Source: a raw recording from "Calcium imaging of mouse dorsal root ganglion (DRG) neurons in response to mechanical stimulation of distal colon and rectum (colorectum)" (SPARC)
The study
The authors remove mouse colorectum with its spinal nerves and T12 to S1 dorsal root ganglia (DRGs), keep them in warm Krebs solution, and image ganglion neurons while stimulating the attached colorectum mechanically (distension, mucosal shear) and chemically. The collection was made to characterise which colorectal afferents respond to which stimuli and where they lie.

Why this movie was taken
It is one of many such recordings, not selected for its content, and may be uneventful. It shows the S1 DRG of mouse 20200123 (female, 16.7 weeks, saline group), live, widefield. VGLUT2 neurons express GCaMP6f (brighter when calcium rises); few of a ganglion's neurons serve the colon. The stimulus, read from the file name, is probably graded distension (15 to 60 mmHg); onset times are not recorded. Top: fluorescence, reduced in size. Bottom: same field, aligned, each spot's rise over baseline relative to its surroundings (black none, white 4%), lightly smoothed; it hides field-wide changes, and movement, focus shifts or debris can light it up; rings or crescents are probably dust. 175 frames, 0 to 34.8 s, one in 12 kept, so brief events can be missed. Scale not recorded; the record's frame rate does not fit this file.

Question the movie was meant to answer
Do any neurons in this ganglion change their calcium signal during the recording, and if so where and when?

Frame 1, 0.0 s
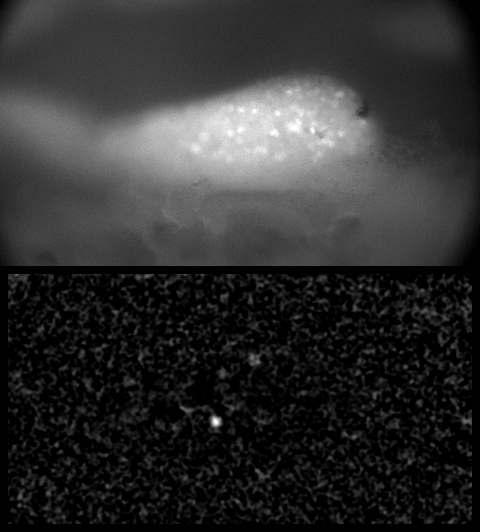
This sacral dorsal root ganglion houses the cell bodies of sensory neurons whose peripheral axons run to pelvic targets, including the colorectum, and whose central axons run to the spinal cord. Stretching the gut wall opens mechanically gated channels in afferent endings. If the resulting spikes invade the soma, voltage-gated calcium channels open, and calcium binding makes GCaMP6f brighter. Graded distension, if that is the stimulus, would test which VGLUT2 neurons respond and at what pressure, though only a few should serve the colon.

The somata appear as bright dots crowded into the swollen part of the ganglion, which tapers into a paler trunk, presumably nerve or root. Their steady brightness mostly reflects indicator amount and depth, so bright cells need not be active.

Most neurons are at rest, but one compact, soma-sized spot on the lower flank, toward the tapering end, is already well above its baseline. It is probably a neuron with raised calcium, either firing spontaneously or already driven by the stimulus; one frame cannot separate these. A fainter spot near the upper margin may be a second, weaker cell. The thin streak beside the bright spot could be an active axon, but slight tissue movement could also produce it.

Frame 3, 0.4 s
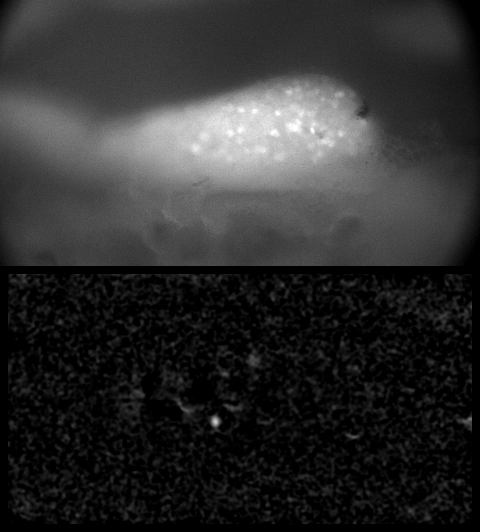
The neuron on the lower flank still holds raised calcium but may be starting to recover. Its soma stays compact and in place while its signal dims modestly and steadily. That pattern suits a decaying transient, with pumps and exchangers clearing calcium and GCaMP6f releasing it once spiking slows or stops. If so, the activity that drove it began before the recording, so this movie cannot link its onset to distension. A small focus shift could also dim it, and the uncertain frame rate makes the decay speed unreliable.

The weaker spot near the upper margin persists and softens slightly, so it remains only a possible second cell. No new soma lights up, and the other neurons show no recruitment.

The streak beside the active cell now looks less like an axon than I suggested: similar faint arcs sit elsewhere, including near other somata, as expected if the tissue shifts slightly or dust interferes.

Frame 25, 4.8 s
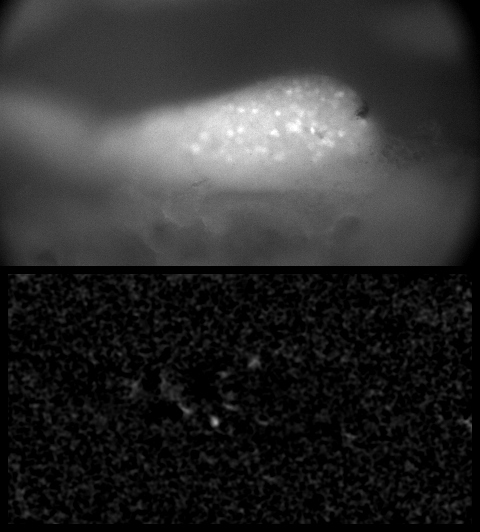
The lower-flank neuron is cycling its calcium rather than simply recovering, which suggests repeated spikes or short bursts. Its signal, about 4% over baseline at the start, falls to roughly a third of that by 1.2 s, returns by 1.8 s, stays high to about 3.2 s, dips near 3.6 s, recovers by 4.4 s and is falling again at 4.8 s. My earlier reading of a single decaying transient therefore looks wrong. Each rise probably reflects spikes opening calcium channels in the soma, and each fall reflects clearance. In this group's earlier work a single spike could brighten a ganglion soma by 3% or more, with return to baseline in 1 to 2 s [PMC6513768], so few spikes may be needed.

The ganglion holds still throughout, so a shift in position cannot explain these swings. Nor does anything mark a stimulus, so the firing looks ongoing rather than evoked, although a steady pressure already applied cannot be excluded.

The weaker spot near the upper margin strengthens modestly from about 0.8 to 3.4 s, then starts to fade, out of step with the first cell. Its diffuse shape suits a deeper, out-of-focus neuron. No other soma is clearly recruited.

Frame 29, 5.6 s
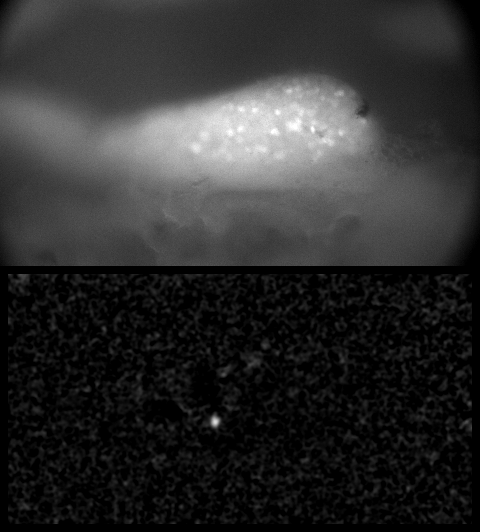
The gut probably receives its first distension step at the end of this interval, because the ganglion, still until now, jerks toward its upper margin between 5.4 and 5.6 s. An inflating colorectum would tug the ganglion through its attached nerve. Another distension recording of this ganglion shows the same kind of jerk, while a mucosal shear recording shows no step of this size.

The lower-flank neuron was already loading calcium. Its soma brightens from about 5.0 s, before the jerk, without moving or spreading, so this rise continues its ongoing firing and is not a response to the step. Calcium from successive spikes probably adds up faster than pumps and exchangers remove it.

The arcs toward the tapering end fade as the ganglion moves, which marks them as edges or dust rather than axons. A tiny spot near the upper margin flares at 5.4 s and has mostly faded by 5.6 s. A soma's GCaMP6f signal should decay over about a second, so the jerk explains this flash better than a spike does. The possible second cell near that margin stays faint, and no other neuron is convincingly recruited yet.

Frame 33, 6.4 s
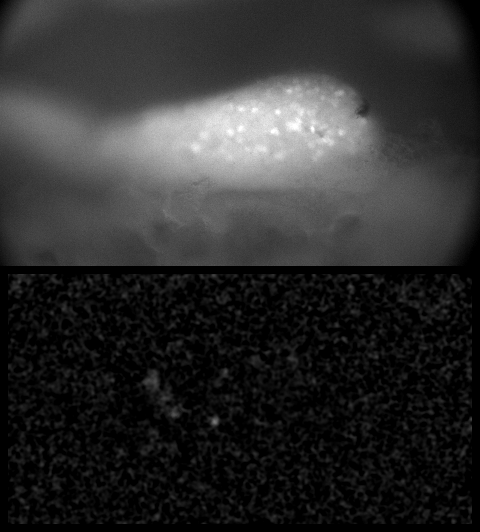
Several neurons toward the tapering end begin to load calcium just after the first probable distension step, as colorectal afferents would if stretch opened mechanically gated channels in their endings. What looks like one elongated patch is a chain of blurred spots. The one nearest the lower flank is clearest, rising from baseline at 5.6 s to about 2.5% by 6.4 s. The raw view shows no sharp somata there, so these are probably cells below the plane of focus. In another distension recording of this ganglion, focused at a different depth, the same region holds compact somata that light up with the steps, which supports cells over displaced tissue.

The ganglion settles in its new position by about 6.0 s and then holds still while the clearest spot continues to brighten, so the shift alone does not account for that rise. The other spots are weaker and more affected by nearby edges.

The lower-flank neuron peaks at 5.8 s and dims by half by 6.4 s, as clearance overtakes entry. Its fall is smooth, like its earlier decays, and shows no sign that the step recruited it.

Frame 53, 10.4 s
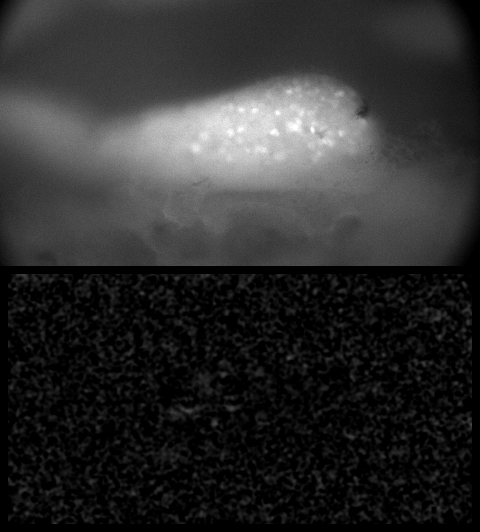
One presumed deep neuron toward the tapering end holds raised calcium for the rest of the first step, as an afferent firing throughout a maintained stretch would. It stays near 2.3% from 6.4 to 10.2 s, while the ganglion holds its displaced position. The ganglion starts to slip back at about 10.2 s, probably as pressure is released, and the cell has barely begun to fall by 10.4 s. Its outline becomes less regular late in the step, and thin streaks appear beside somata as the ganglion moves, so edges add to the picture without explaining the sustained rise. A cloudier patch nearer the visible somata also builds slowly and may be another blurred cell.

If the sequence is this group's published one, the step is 15 mmHg for 5 s [PMC6513768], which would make this a low-threshold afferent.

The lower-flank neuron finishes its recovery, rests from about 7.6 to 9.0 s, then gives two brief rises of about 2% near 9.2 to 9.4 and 10.0 s. Each starts abruptly and fades within a second, as a spike or short burst would, and both begin while the ganglion is still.

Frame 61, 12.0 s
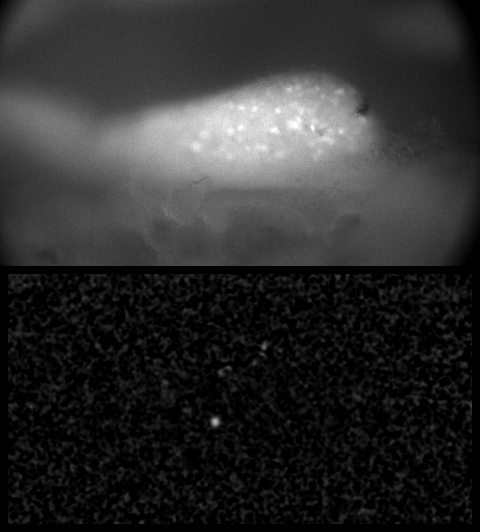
The deep neuron that fired through the first step now recovers, as expected when stretch ends and calcium is cleared. The ganglion is back at rest by about 10.9 s, and the cell's signal falls from about 2.2% at 10.4 s to 0.3% by 11.6 s, trailing the movement by roughly half a second. That lag suits GCaMP6f decay better than a change of position, which would act at once.

The lower-flank neuron is active again. Its soma brightens abruptly at 11.2 s and higher at 11.8 s, and stays compact and bright at 12.0 s. These rises begin while the ganglion rests, so they are probably further ongoing spikes rather than a response to stretch.

A second distension step probably begins at the end. Between 11.8 and 12.0 s the ganglion jumps toward its upper margin about twice as far as in the first step, as a higher pressure would pull it. Two small spots near that margin flash at 11.8 s and are fading by 12.0 s. They accompany the jump and vanish too fast for a somatic calcium signal, so they are probably displaced edges.

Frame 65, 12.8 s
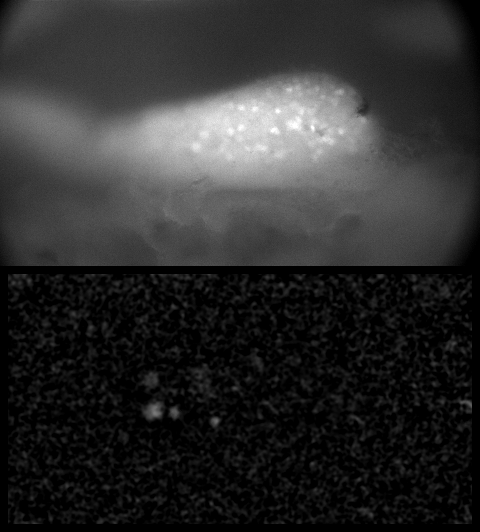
The second distension step probably recruits the deep neurons toward the tapering end, this time in larger number. The cell that responded to the first step rises again, from about 0.7% at 12.0 s to 2.5% by 12.6 s. Beside it a broader spot, barely raised in the first step, climbs from baseline to about 1.8%, and a fainter spot toward the upper margin joins them. Their rounded shapes suit blurred somata below focus. A neuron that joins only at the second step could have a higher threshold, which in this group's scheme marks a possible nociceptor if the step is 30 mmHg [PMC6513768].

The ganglion reaches its new position by 12.0 s, and the signals climb over the following half second or so while it holds nearly still. Calcium building up during a spike train fits that delay better than the jump itself, although edges may add to the faintest spot.

The lower-flank neuron peaks at 12.2 s and loses about half its signal by 12.8 s, with the same roughly one-second decay as before. It fades as the others rise because its last spikes came before or around the step, not because the two are linked.

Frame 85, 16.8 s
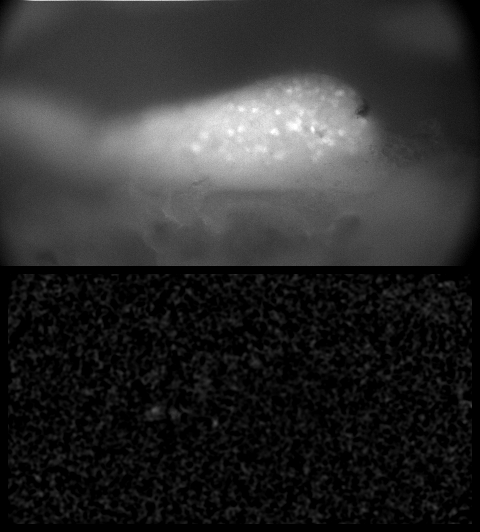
The presumed deep neurons stay active through the second step, as afferents driven by maintained stretch would. The smaller cell remains near 2.4%, and the broad spot near 1.6% until 15.8 s. The broad spot then drops to about 1% at 16.0 s although the ganglion has not moved, which suggests that this neuron slows its firing before the pressure falls. A cloudier patch nearer the visible somata builds to about 15 s and may be a further blurred cell. The diffuse spot near the upper margin, seen early on, returns weakly.

The ganglion holds its displaced position to 16.6 s and slips back by 16.8 s, so the step lasts just under 5 s by these labels, close to the 5 s used in this group's published protocol [PMC6513768]. The smaller cell is still raised at that moment.

The lower-flank neuron keeps its own time. It falls to rest by about 14.2 s, then gives brief rises of about 2% near 15.2 and 16.4 s, both while the ganglion is still. That independence supports ongoing firing unrelated to the step.

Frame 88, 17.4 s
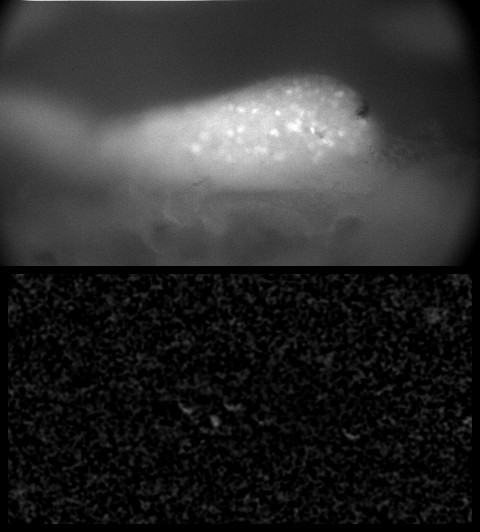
The deep neurons toward the tapering end recover after the second step, as expected once stretch ends and firing slows. The ganglion slides back almost to its resting position by 17.4 s. The broad spot falls close to baseline, while the smaller cell still holds about 1%, so its fall trails the movement, as slow unbinding of calcium from GCaMP6f would make it.

The lower-flank neuron rises again, abruptly between 17.0 and 17.2 s, and then begins to decay by 17.4 s. A sudden rise followed by a slower fall suits a spike or short burst.

Crescents appear along the edges of other somata as the ganglion returns. They were also present at rest before each step and absent while it was displaced, so they follow position and not calcium. Somata firing throughout their cytoplasm should brighten as filled discs, as the lower-flank cell does. Because the tissue is moving here, this particular rise is weaker evidence than those in still periods. No other neuron is convincingly recruited.

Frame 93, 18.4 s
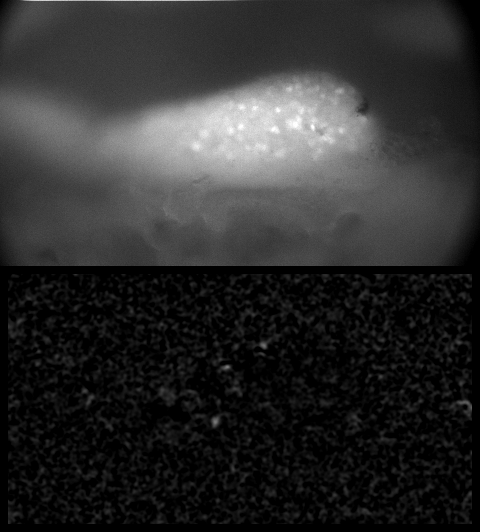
The lower-flank neuron recovers briefly and then loads calcium again, as a pause followed by renewed spiking would produce. Its signal falls to about 0.7% by 18.0 s, turns up at 18.2 s and reaches about 2.2% at 18.4 s. The upturn begins while the ganglion is still at rest, so distension need not have caused it.

The smaller deep neuron toward the tapering end completes its fall, reaching baseline by 18.2 to 18.4 s, well after the ganglion stopped moving. Crescents beside other somata persist until the end of this rest and weaken with the next shift.

A third distension step probably starts between 18.2 and 18.4 s, when the ganglion jumps toward its upper margin farther than in either earlier step. Two small spots near that margin flare with the jump, as they did near 5.4 and 11.8 s. One carries a faint arc, and both earlier flashes died within a few tenths of a second, so displaced edges remain likelier than a brief burst from afferents at the onset of stretch.

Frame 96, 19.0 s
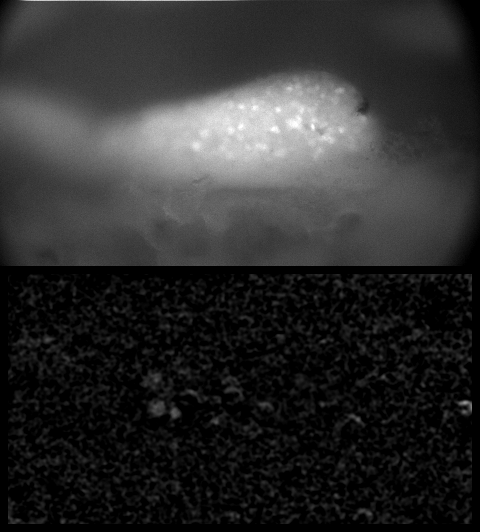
The presumed deep neurons toward the tapering end fire again as the third step takes hold, as afferents driven by renewed stretch would. The smaller cell climbs from baseline at 18.4 s to about 2.5% by 18.8 s, and the broad spot and the fainter patch toward the upper margin rise with it at the sites seen before. Their return to fixed places with each step supports cell bodies with a shared stimulus.

The repeated order of upper-margin flashes, a falling lower-flank signal and rising deep cells follows the pressure cycle. Onsets come about 6.4 s apart by these labels, and the ganglion's displacement grows roughly 1:2:3 over the three steps, as equal pressure increments such as 15, 30 and 45 mmHg might produce. The smaller cell's response does not grow in that proportion, which argues that movement does not generate it.

The flashes come from the jump itself, and crescents on other somata follow the new position. The lower-flank neuron decays to about 1.3% by 19.0 s. Its peak near this step may be coincidence, because it also rises between steps.

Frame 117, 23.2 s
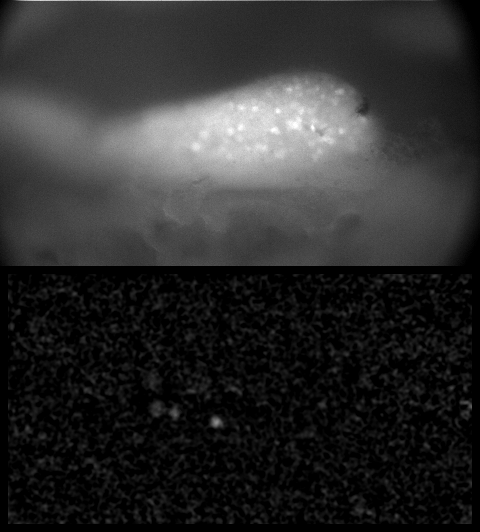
The smaller deep neuron fires throughout the third step, staying near 2.6% while the ganglion holds its displaced position. The broad spot beside it is weaker, about 0.8%, although the ganglion moved farther than in the second step, where this spot reached 1.6%. A signal made only by displacement should not shrink as displacement grows, so this neuron may be adapting or only partly recruited. Crescents persist on other somata for as long as the ganglion stays displaced.

The lower-flank neuron remains independently active. It rests from about 19.4 to 20.6 s, rises to about 2% near 21.0 s, decays by 22.4 s, rises again at 22.6 s and climbs to about 2.6% at 23.2 s. The 21.0 and 22.6 s rises come while the ganglion is still, which makes them good evidence for real calcium changes. Spacing of one to two seconds suits slow ongoing firing.

The ganglion begins to slip back at 23.2 s, probably as pressure is released, and the crescents weaken. No other soma is clearly recruited.

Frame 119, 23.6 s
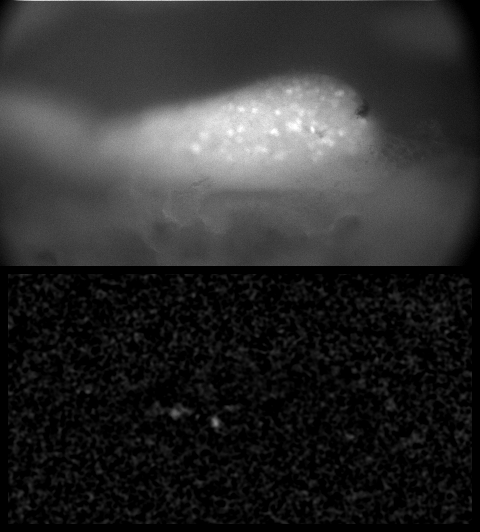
The deep neurons toward the tapering end part company as the third step is released. The ganglion slides most of the way back to rest by 23.6 s and the faint patch toward the upper margin sinks. The broad spot also looks weaker, but the smaller cell keeps a signal of about 2.5%. After the second step this same cell was already falling at the equivalent moment, so it has probably not stopped firing with the release this time. Continued discharge after an intense stretch would do this, and retained pressure in part of the gut could too. Its outline looks irregular because a crescent at a neighbouring edge reappears beside it.

The lower-flank neuron passes a peak near 23.2 to 23.4 s and falls to about 1.7% by 23.6 s, as clearance overtakes entry. It also narrows slightly, so the movement probably contributes. No other soma is convincingly recruited.

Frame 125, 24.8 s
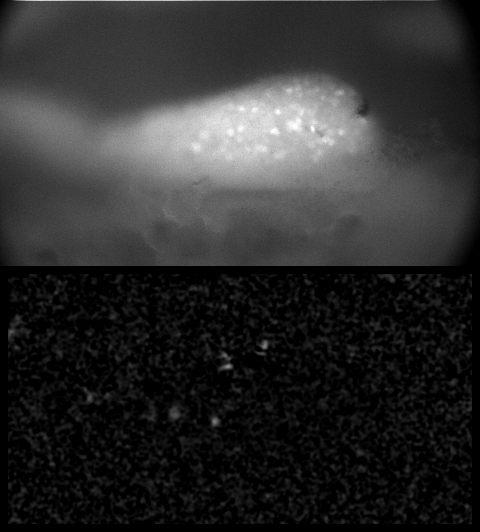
The smaller deep neuron keeps its calcium raised in the rest between steps, which suggests an afterdischarge outlasting the third stretch. Its signal stays near 2.5% from 23.6 to 24.6 s, although the ganglion is back within a small fraction of its earlier displacement from about 24.0 s. At the same resting position it was near baseline before the first step and around 18.2 s, so position cannot explain it. The branched outline comes from a crescent beside it, and the cell looks rounder once the next shift removes that edge. The broad spot falls close to baseline by about 24.2 s, as a neuron that stops with the stretch would.

The lower-flank neuron rises again at 23.8 s, decays to about 1.1% by 24.6 s and turns up at 24.8 s. That last rise coincides with a new jump of the ganglion, so it is less secure.

The jump at 24.8 s probably starts a fourth step. Paired streaks, an arc and a small spot toward the upper margin sharpen with it. Calcium filling a soma should not split into lines, so these are displaced edges.

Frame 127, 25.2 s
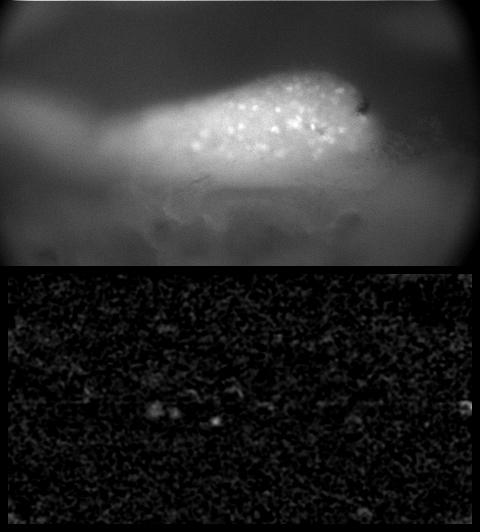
The fourth distension step takes hold, and the broad deep spot responds while its smaller neighbour has little left to gain. The broad spot rises from about 0.5% at 24.8 s to 1.3% at 25.0 s. The smaller cell stays near 2.3 to 2.5% across the onset, so its continuing discharge from the previous step probably masks any new recruitment.

The ganglion moves about as far as in the third step, not farther. If the pressures follow this group's published series of 15, 30, 45 and 60 mmHg [PMC6513768], the stretched gut or its nerve attachments may be near their limit, although displacement measures pressure only indirectly.

The streaks and spot toward the upper margin are nearly gone by 25.0 s, once the jump is over. This is their fourth appearance, each time with a step, so they mark the tug on the tissue and not recruited neurons. The lower-flank neuron peaks near 2.9% at 25.0 s and has begun to decay by 25.2 s. It peaks around every step, so some influence of stretch remains possible, but the upturns before the second and third steps began before the ganglion moved.

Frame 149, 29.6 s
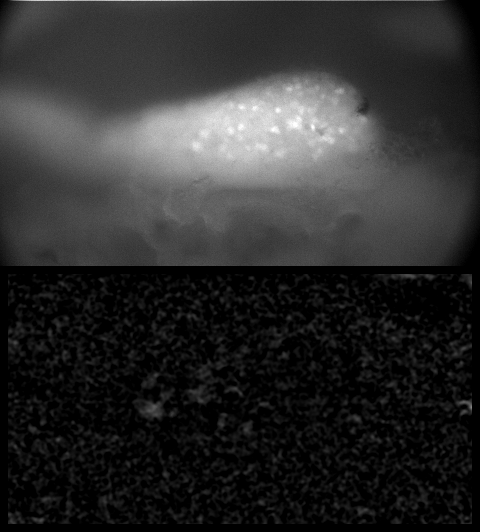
The deep neurons toward the tapering end fire unevenly through the fourth step, as separate afferents adapting at their own rates would. The broad spot reaches about 1.7% at 25.6 s, dips to 0.6% near 27.0 s and recovers to 1.4% by 28.0 s. The smaller cell stays near 2.4% until about 27 s, then sags with irregular recoveries to about 1.8% by 29.6 s. The ganglion drifts only slightly meanwhile, so movement does not readily explain these opposite changes. The broad spot does spread and lose its outline late, so focus or a neighbouring blurred cell probably adds to it.

The cloudy patch nearer the visible somata builds again, as in the earlier steps, and may be another deep cell. Crescents at neighbouring edges persist for as long as the ganglion stays displaced.

The lower-flank neuron decays from 25.2 s, is close to baseline by 26.4 s and stays there, its longest silence so far. Its earlier rises came every second or two, so it has probably stopped spiking for now, and prolonged stretch might be suppressing it. Two faint smudges nearby at 29.6 s are too weak to call responses.

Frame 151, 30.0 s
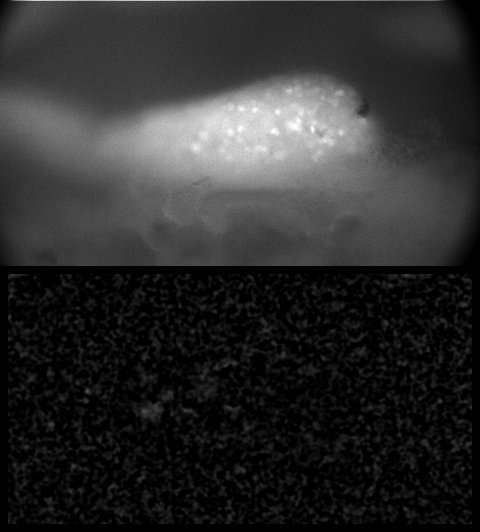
The fourth stretch is probably being released, and the deep neurons begin to lose calcium as their drive weakens. The ganglion slips back more than half way to rest between 29.6 and 30.0 s. The broad spot dims from about 1.2 to 0.8%, and the cloudy patch nearer the visible somata weakens too. The smaller cell changes little, about 1.8 to 1.7%, so it again outlasts the start of release.

The step has lasted just under 5 s by these labels, like the earlier ones. That regularity points to a timed stimulus rather than bath flow or spontaneous gut contractions. In this group's published preparation the bath also contains nifedipine [PMC6513768], which would relax gut muscle.

The lower-flank neuron stays silent. The two smudges near it vanish by 29.8 s, and a thin arc that appears toward the upper margin as the tissue moves looks like a displaced edge rather than a filled soma. No neuron is newly recruited.

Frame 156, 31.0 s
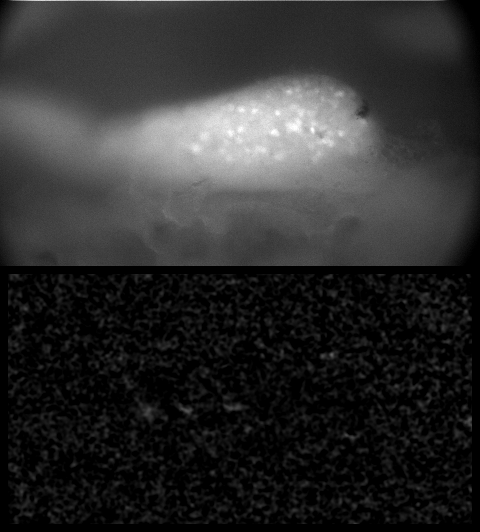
The deep neurons continue to recover from the fourth stretch, as cells would when firing slows and calcium clearance catches up. The smaller cell falls steadily from about 1.7 to 0.7% by 31.0 s, while the ganglion settles back almost to rest. The broad spot fades more slowly, leaving a ragged patch of about 0.6%, and the cloudy patch loses strength.

Crescents strengthen along at least two visible somata. They have done so at every return to the resting position, so they follow where the ganglion sits and not calcium in those cells.

The lower-flank neuron is silent until 30.8 s and shows only a small upturn at 31.0 s, too brief so far to call a spike. A weak, uneven spot also develops toward the upper margin from about 30.4 to 31.0 s. Unlike the earlier flashes there it comes without a jump of the ganglion, but it is too faint to call a response. No further step begins.

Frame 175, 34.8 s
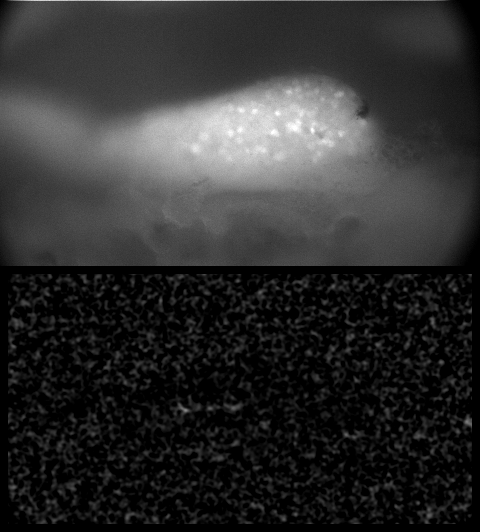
The smaller deep neuron probably keeps firing after the last stretch. Its signal, close to 1% by 31 s, climbs to about 2.3% at 32.0 to 32.4 s, falls to near 1%, and climbs again to about 2.6% at 34.0 to 34.2 s. The ganglion is at rest and still throughout, so movement cannot produce these rises, and each decays over about a second, as somatic GCaMP6f should. This looks like afterdischarge in bursts, although spontaneous firing acquired during the recording is also possible. The crescent beside the cell partly masks it.

The broad spot and the other deep patches fall to near baseline, as neurons that stop with the stretch would. The lower-flank neuron gives small rises of about 1% near 31.0, 32.2 and 34.0 s, so its ongoing firing may be resuming weakly.

Crescents beside two visible somata persist because the ganglion stays at rest. No fifth step comes, which suits a four-step distension series.

Overall, at least one neuron, the smaller deep cell, responds to the steps, several blurred neighbours probably do so too, and the lower-flank neuron fires independently of them. Most visible somata show no convincing change.

